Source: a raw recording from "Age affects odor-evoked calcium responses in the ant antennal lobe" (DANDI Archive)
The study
The authors image odour-evoked calcium signals in the antennal lobe of living clonal raider ants (Ooceraea biroi), comparing young, nurse-like workers (about two weeks) with older, forager-like workers (about two months). Ants received one of five general odorants, two alarm pheromones or paraffin oil solvent.

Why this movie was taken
It is one of many recordings in the collection, not selected for its content: a 20-day-old worker given 48% ethanol (v/v in paraffin oil), a general odorant, triggered from 2.4 to 7.4 s. GCaMP6s is expressed in Orco-positive olfactory sensory neurons, whose axons end in the glomeruli; brighter means more calcium. Two-photon, right antennal lobe, up lateral, right anterior. Top row: mean of 4 planes 25-70 µm deep; bottom: mean of 4 planes 85-130 µm deep; glomeruli outside these are missed. Left: fluorescence, contrast set per row. Right: smoothed dF/F against the first 3 volumes; dark grey no change, brighter a rise, black a fall. 40 volumes, 1.21 s apart, 0-47.18 s; pixels 0.385 µm. Planes are aligned in x and y only; depth shifts can cause flicker or mottling, and bleaching is uncorrected.

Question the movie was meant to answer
Does calcium in the sensory axons of the antennal lobe change around the ethanol stimulus and, if so, where, when and in which direction?

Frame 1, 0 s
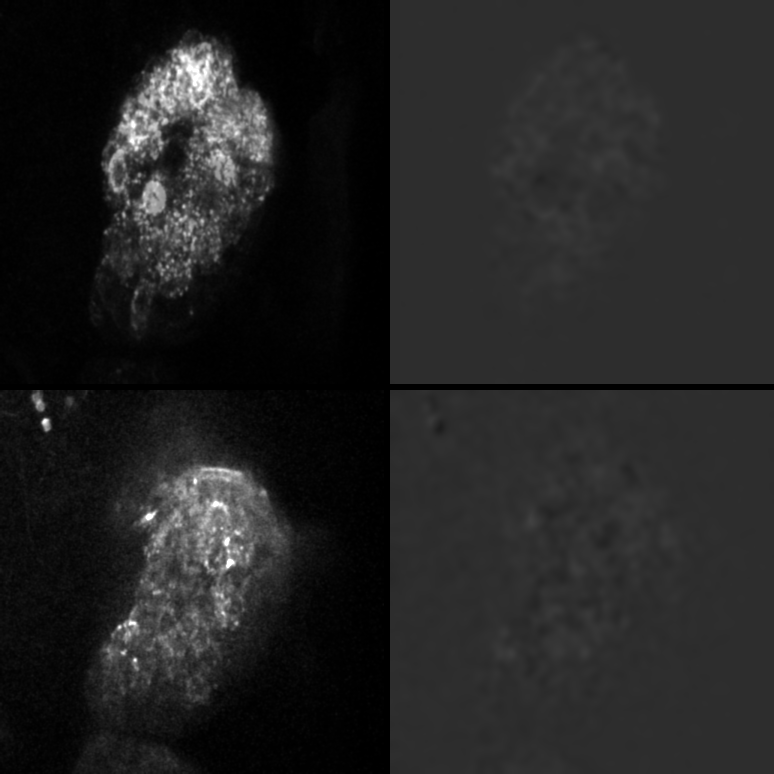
The axon terminals of the ant's olfactory sensory neurons are at rest, about two volumes before the ethanol trigger. These neurons have their cell bodies in the antenna, where an odorant receptor paired with the co-receptor Orco forms an odour-gated cation channel. Their spikes travel to the antennal lobe and open calcium channels in the terminals, driving transmitter release onto projection neurons and local interneurons. From work in insects generally, neurons sharing a receptor converge on the same glomerulus, so an odour should appear as a set of active glomeruli; clonal raider ants have roughly 500.

GCaMP6s fills the superficial lobe with closely packed, granular terminals. A few glomeruli stand out as compact bright bodies, others as rings, probably because sensory axons end mainly in the glomerular rim. The dark central gap probably holds tracts or unlabelled neurites. The deeper lobe is dimmer and less sharply divided. Resting brightness mixes indicator level with basal calcium, so it does not rank activity.

dF/F shows only faint mottling at both depths, with no discrete glomerulus active; this volume belongs to its own baseline. The experiment now asks which terminals, if any, ethanol excites or suppresses, and for how long.

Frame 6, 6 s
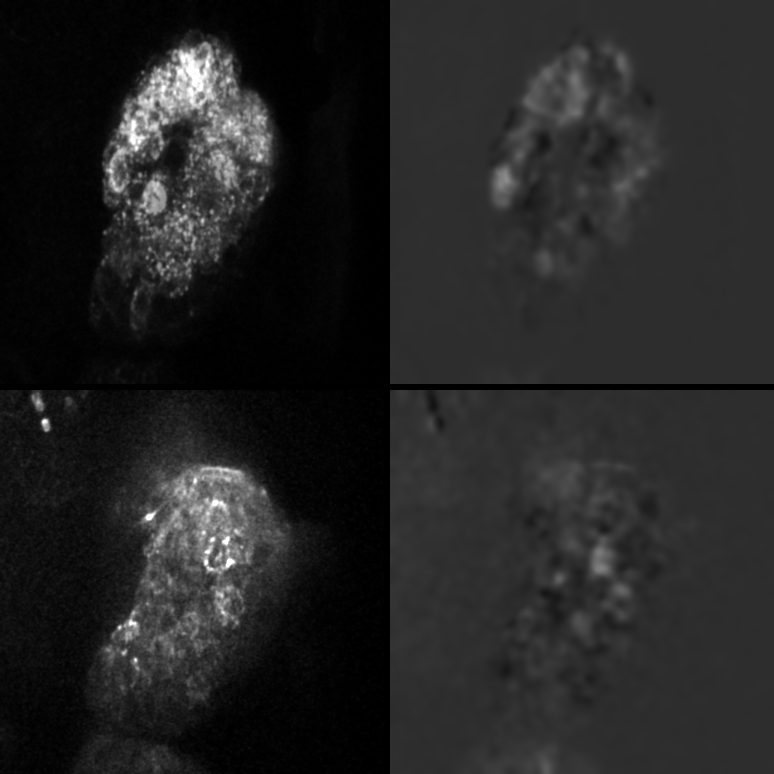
Ethanol has probably begun to excite a subset of the Orco-positive sensory axons, and calcium is building in their terminals. Superficially, the lobe shows only a slight, edge-weighted dip at 4 s, then discrete rises by 5 s. The clearest is in a ring-like glomerulus at the posterior margin, already near its maximum at about +33%, while a broader lateral group and weaker anterior and medial patches keep strengthening to 6 s. The lag of one to two volumes after the trigger probably combines odour delivery, calcium build-up and GCaMP6s kinetics. The compact bright glomerulus nearby hardly changes, so the response is selective and resting brightness does not predict it.

Deeper, a ring-shaped glomerulus and its neighbour start more slowly, about +10% at 5 s and +20 to +30% at 6 s. Their outlines also sharpen and tissue outside the lobe changes, so a depth shift could add to the signal. It is unlikely to be the whole cause: a second ethanol trial in the same ant raises these two deep glomeruli and the superficial posterior and lateral terminals in the same pattern, and an ethylpyrazine trial in that ant does not. Spike-driven calcium entry is therefore the better reading at both depths. The scattered dark patches are not yet evidence of suppression.

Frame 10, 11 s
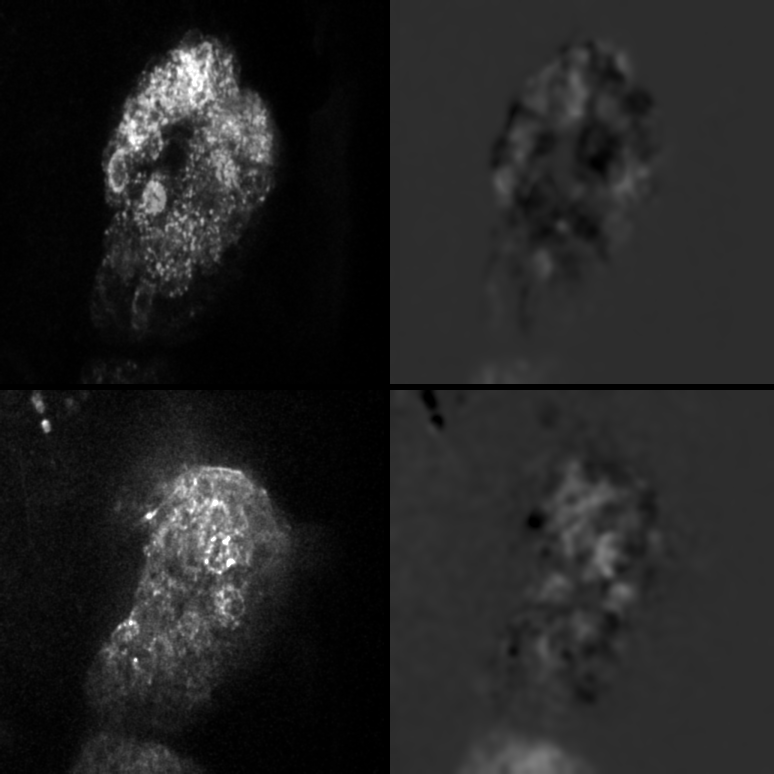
The superficial sensory terminals are probably clearing calcium as ethanol drive ends. The posterior ring-like glomerulus is strongest at 6 s, about +36%, eases only slightly while the trigger is still open, and falls to about +13% by 11 s. The lateral group climbs to a lower plateau of about +18% that lasts to 8 s, then drops to about +5% by 11 s, so it does not outlast the posterior one. Loss of receptor drive, calcium extrusion and GCaMP6s unbinding could explain both declines. Presynaptic inhibition may help: in Drosophila, GABA receptors on these terminals sharpen the end of responses to strong odours (PMC4994068).

The deeper glomeruli follow a slower course: the ring-shaped one peaks near +50% and its neighbour near +33% at 8 s, just after the trigger closes, a broader lateral area joins, and much of this persists at 11 s. The deep ring peaks equally late in a second ethanol trial of the same ant, so lingering odour or slower receptors are likelier causes than drift alone. Labelled tissue beyond the medial edge brightens strongly over the same volumes while keeping its outline. That could be slow calcium in neighbouring axons or movement in depth.

Dips spread through the superficial centre and around the compact bright glomerulus, mostly after 8 s. Dips of similar size form in the compact glomerulus during ethylpyrazine too, so they do not show inhibition by ethanol.

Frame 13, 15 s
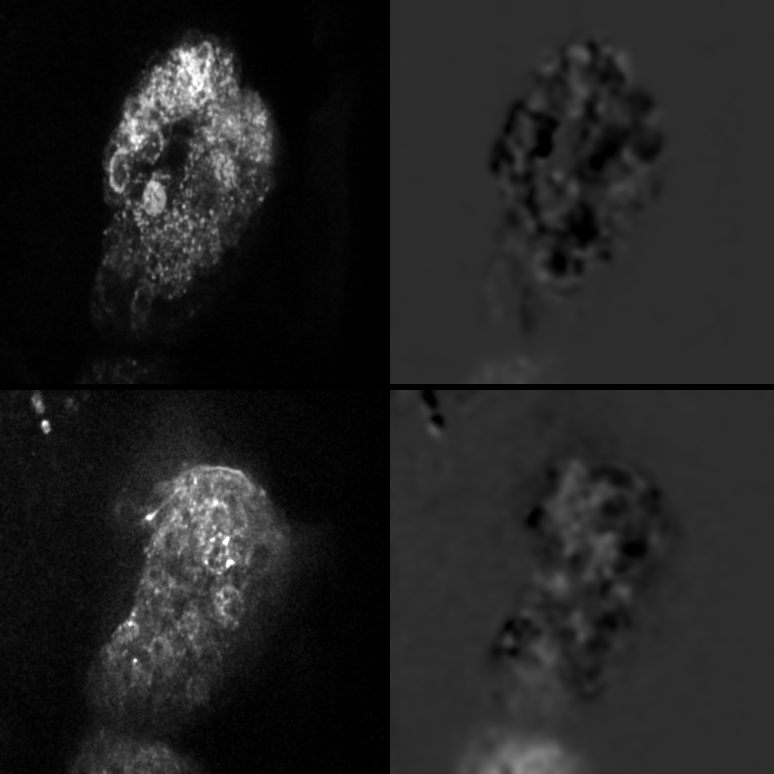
The ethanol-evoked calcium is probably draining from the remaining active terminals, with pumps and exchangers extruding it now that receptor drive has ended. In the deeper lobe, the ring-shaped glomerulus and its neighbour still stand out at 12 s, at about +25%, then fade unevenly to about +10% by 15 s. This decline fits a real, slower response there, perhaps from lingering odour or slower-adapting receptors. Labelled tissue beyond the medial edge, possibly part of the neighbouring lobe, instead reaches its greatest brightness at about 15 s. Its outline hardly moves, so a slow calcium rise there is possible, although a shift in depth is not excluded.

In the superficial lobe, the posterior and lateral rises have largely gone and dips deepen in a mosaic. Inhibition below basal calcium is possible, but a ring beside the posterior glomerulus becomes more sharply outlined as its interior darkens, and the compact bright glomerulus gains a dark rim at 12-13 s that does not persist. Both fit axons moving through the focal planes, so these dips remain weak evidence for suppression.

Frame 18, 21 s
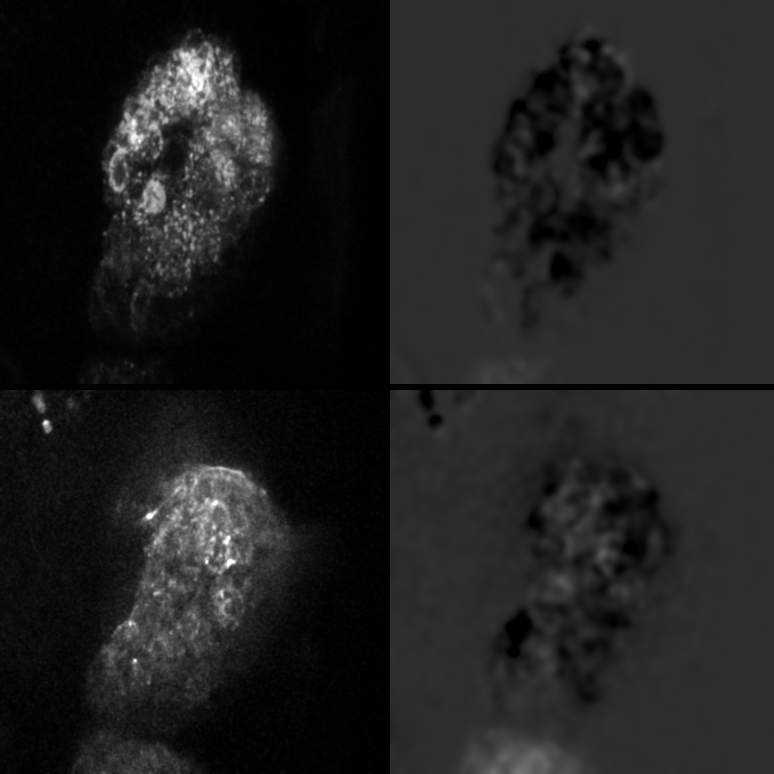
The superficial sensory terminals have probably returned to rest after ethanol, since no glomerulus there regains a sustained rise above baseline. Dips now dominate, but much of their variation is too abrupt and regional for a slow calcium change. The medial group darkens strongly at 16 s, eases over 17-18 s, returns in almost the same shape at 19 s, then weakens at 21 s as lateral and anterior terminals darken. Body or brain movement carrying axons through the focal planes would explain this switching better than waves of inhibition. The dark rim of the compact bright glomerulus reappears at 17-18 and 21 s, also as movement would predict. A medial spot and the anterior margin stay low throughout, leaving room for bleaching, lasting drift or modest suppression.

Deeper, only weak, mottled rises remain around the ring-shaped glomerulus, about +10% by 21 s, so the slow response there is nearly over. A posteromedial patch darkens as its bright rim fades, probably a loss of focus. Tissue beyond the medial edge is still raised but has begun a slow, smooth decline.

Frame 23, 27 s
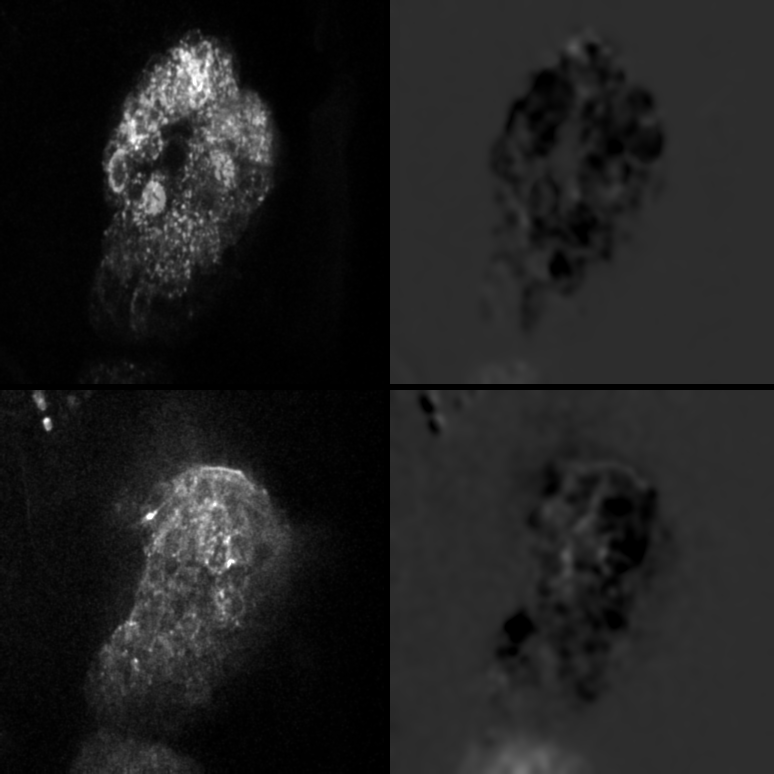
The sensory axons remain without odour drive, and no glomerulus mounts a second response or an off-response some 14-20 s after the trigger closed. Superficially, the terminals' dips ease at 22 s, deepen across the lateral, posterior and anterior lobe at 23-24 s, then ease again by 25 s. The deeper lobe moves the opposite way: its central mottled rises strengthen at 23 s as the superficial lobe darkens, then fade by 25-27 s as that lobe recovers. One depth dimming while the other brightens probably reflects movement of the tissue along the optical axis, rather than separate calcium events in two sets of axons.

By 27 s the deep ring-shaped glomerulus no longer stands out and terminals on its anterior side are darker, while a thin lateral rim brightens, as a focal shift would produce. The deep rise at 23 s is small and lies mainly in the centre of the lobe. It barely involves the ring-shaped glomerulus and its neighbour, which led the ethanol response, so it does not undermine that response. The persistent medial spot and anterior dips could still include bleaching or modest suppression.

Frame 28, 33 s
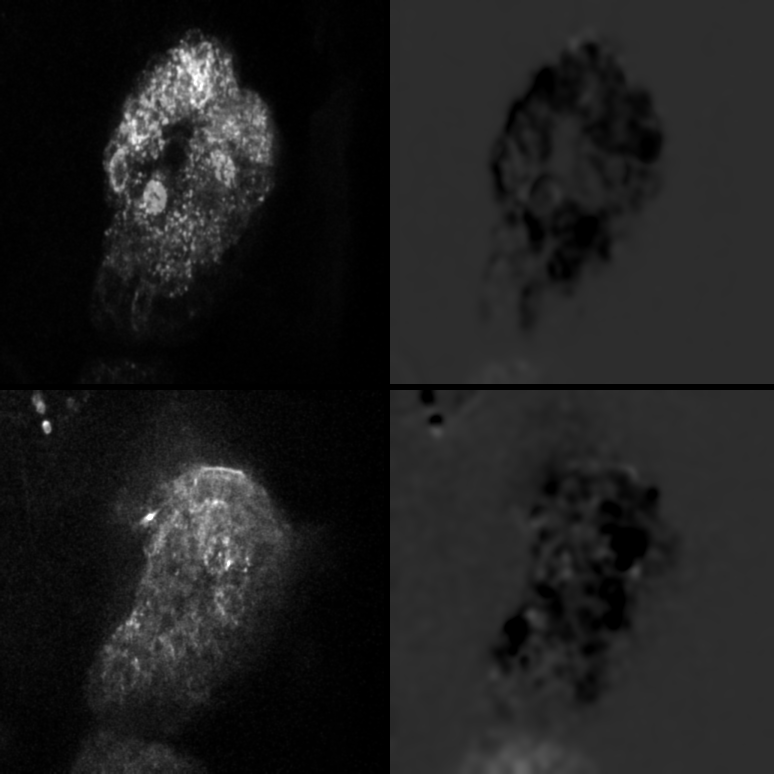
The sensory axons still show no renewed odour drive, and no glomerulus develops a sustained rise some 20-25 s after the trigger closed. Superficially, the posterolateral dips hold until about 30 s, then ease as terminals in the medial group darken at 31-33 s, leaving a thin dark line along the posterior margin. Such an edge-following line, together with an abrupt regional switch, suggests displaced tissue rather than spreading inhibition.

In the deeper lobe, the dips around the ring-shaped glomerulus enlarge from 30-31 s and extend medially along the anterior side, while its outline blurs. A small bright structure outside the lobe acquires a paired dark and bright edge over the same volumes, so movement probably contributes here too. Both depths now lose signal in places, so the opposite swings I described at 22-27 s do not hold throughout. Residual bleaching or reduced basal calcium remains possible, but neither would easily produce such a stepwise change.

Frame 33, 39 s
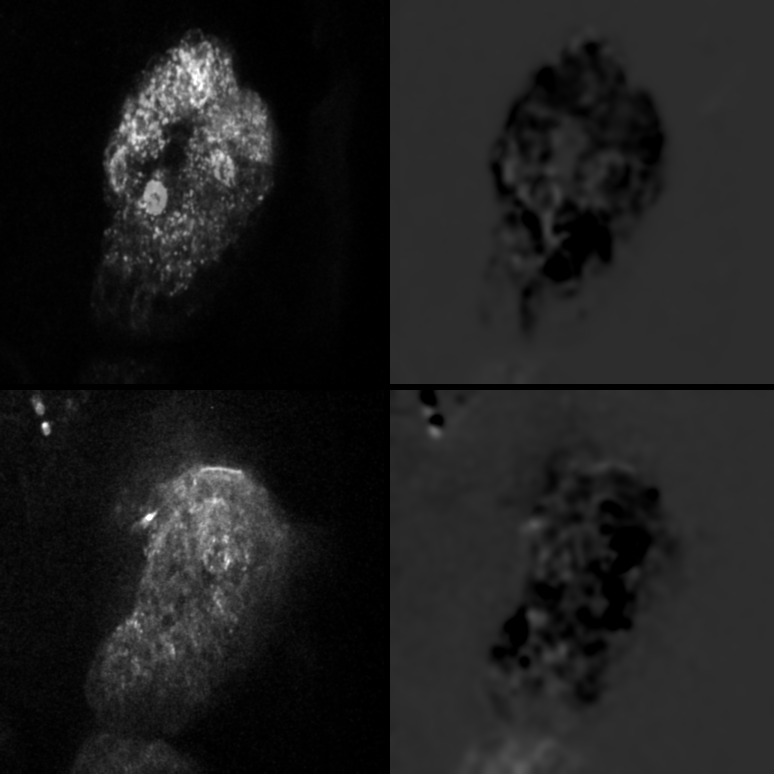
The superficial sensory axons still show no renewed response to ethanol some 26-32 s after the trigger closed. The medial terminals stay dim to 35 s, recover partly at 36 s while a posterolateral patch remains dark, then drop abruptly to their deepest dip at 38-39 s. This matches the earlier switching at 16-19 s, so it is probably renewed displacement rather than synaptic inhibition locked to the odour.

The resting structure supports this: by 39 s the compact bright glomerulus looks more solid, the posterior ring-like one loses its clear outline, and the faint medial rings change shape. Thin, slightly raised bands appear between the dark medial areas and near the posterior glomerulus, but they follow edges and arise with the shift, so they are not convincing calcium entry.

In the deeper lobe, terminals along the anterior side stay low and their dips merge somewhat. Such persistence leaves room for bleaching, lasting drift or lower basal calcium, which this recording cannot separate.

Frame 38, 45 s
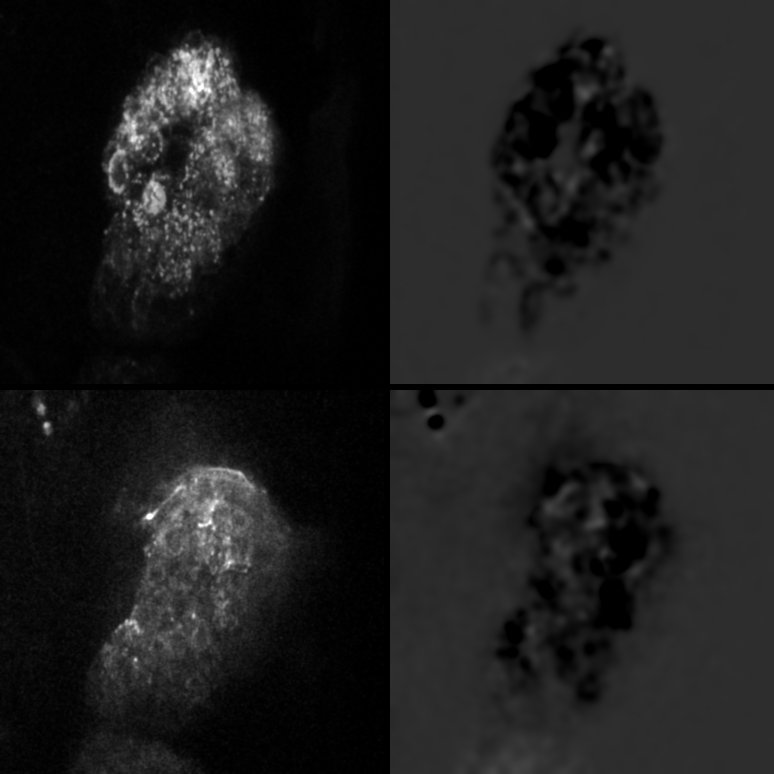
The superficial sensory axons show no late ethanol response. Instead, the tissue is probably tilting or shifting back through the focal planes. From 39 to 45 s the medial terminals recover steadily, while lateral, posterior and anterior terminals dim, mostly after 42 s. This exchange is gradual, so its timing alone would not exclude a slow calcium change. Resting anatomy changes with it, however: the posterior ring-like glomerulus regains its outline, a second ring emerges beside it, an anterior oval glomerulus breaks into speckles, and the compact bright one turns granular again. Calcium alone would not redraw these boundaries. Thin raised lines between the dips follow the reappearing structures.

Deeper, thin bright profiles appear along the posterolateral edge and within the lobe, as new neurites or membranes would on entering focus. The anterior dips persist, so bleaching or lower basal calcium remains possible. A similar deep anterior dip forms in the same ant during ethylpyrazine, so it is not evidence that ethanol suppresses these axons.

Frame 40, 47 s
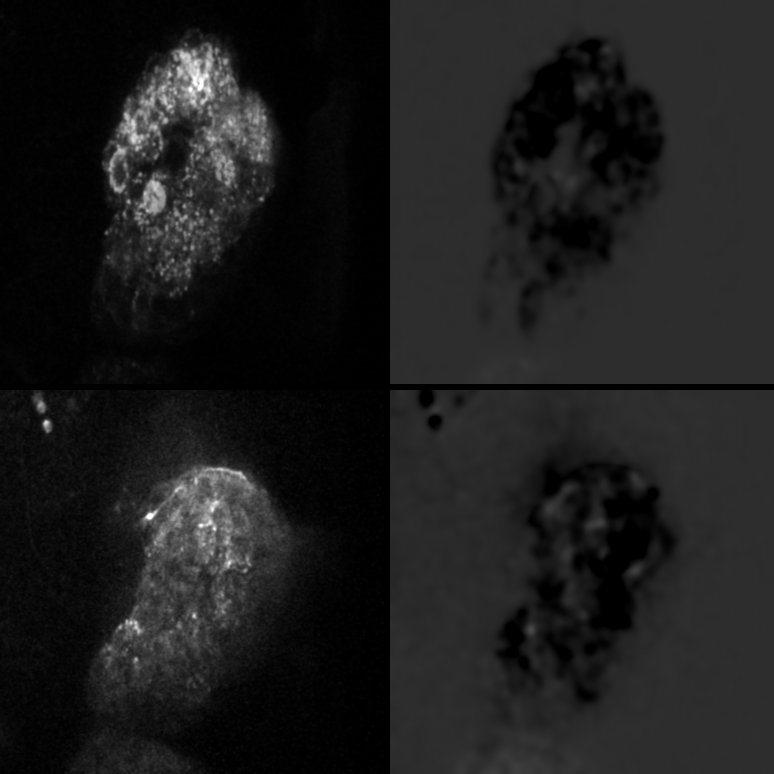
The sensory axons end the recording without a renewed ethanol response, about 40 s after the trigger closed, while the tissue probably keeps shifting through focus. Superficially, the lateral and anterior dips persist, and the medial dip broadens mainly at 47 s as the small round dip beside it softens. Over the same step the compact bright glomerulus looks more solid again, the anterior oval one regains its outline, and the thin raised line near the posterior glomerulus vanishes. The return shift I described at 45 s has therefore partly reversed.

Deeper, the anterior dips merge into a nearly continuous band while a thin bright profile within the lobe fades, again suggesting displacement. Both depths now sit about 20% below their starting brightness. The same ant loses 13-17% over an ethylpyrazine trial without this response, so bleaching probably accounts for much of the lasting loss.

Overall, the recording supports a brief, selective calcium rise: fast in superficial posterior terminals from about 5 s, with a lateral group close behind, and slower in two deep glomeruli that peak at 8 s. Both reappear in a second ethanol trial of this ant. Sustained suppression is not established.

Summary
Olfactory sensory neurons turn odour binding in the antenna into spikes, which open calcium channels in their antennal-lobe terminals and drive transmitter release; GCaMP6s reports that calcium. At 0 s the Orco-positive terminals were at rest. One to two volumes after the 2.4 s trigger, superficial posterior and lateral terminals brightened. The posterior ring-like glomerulus was almost at its peak (about +36%) by 5-6 s and fell to about +13% by 11 s; the lateral group held a lower plateau to 8 s and declined over a similar period. The deep ring-shaped glomerulus and its neighbour rose more slowly, peaked at about +50% and +33% at 8 s, and faded to about +10% by 15 s. Ending receptor drive, calcium extrusion and presynaptic inhibition could produce these declines, but none was measured. From about 16 s no glomerulus showed a sustained second response. Dips dominated instead, switching abruptly between regions (16-19, 36-39 s) as glomerular outlines changed, so the tissue was probably moving through focus on top of a slow loss, probably largely bleaching.

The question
Yes, for this ant. Calcium very probably rises in a subset of sensory terminals: superficial posterior and lateral glomeruli from 5 s, mostly gone by 12-13 s, and two deep glomeruli that peak at 8 s and are weak by 15 s. A second ethanol trial in the same ant raises the same places with similar timing, whereas ethylpyrazine does not, which argues against airflow, bleaching or chance movement as the main cause. Two other young ants given ethanol show smaller rises, mainly in lateral terminals, and one shows no clear deep rise, so strength varies between animals or preparations. The later dips do not establish suppression: dips of similar depth develop under ethylpyrazine. No solvent trial was compared, so a paraffin-oil contribution is not strictly excluded, and unimaged glomeruli remain unknown.

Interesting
1. Ethanol drives terminals with different time courses: the superficial posterior ring is nearly at its peak by 5 s, while the deep ring is then only about a fifth of the way up and peaks at 8 s. The repeat trial shows the same difference. Receptor affinity, odour access or uneven local inhibition could cause it. Confidence is moderate that the difference is real, low on its cause. Pulses of varied length and concentration, with GABA receptors blocked and a calcium-independent reference fluorophore, would test this.

2. Sensory axons form a compact, bright body in one glomerulus but a rim in others, and the compact one shows no clear ethanol response in either trial. Axon density or arbor layout may differ by receptor type. The shape difference is fairly secure, its meaning speculative. High-resolution stacks with a synaptic marker, plus an odour panel, would help.

3. Labelled tissue beyond the medial edge, possibly part of the neighbouring lobe, brightens from 5-6 s, more than doubles by 10 s, peaks near 15 s and slides most of the way back by 47 s, while its outline shifts by only about 1 µm. A slow calcium rise in those axons is possible, but so is movement in depth, and it does not recur in the second ethanol trial. Confidence is low. Imaging both lobes with a reference fluorophore during repeated odour, solvent and blank trials would distinguish them.

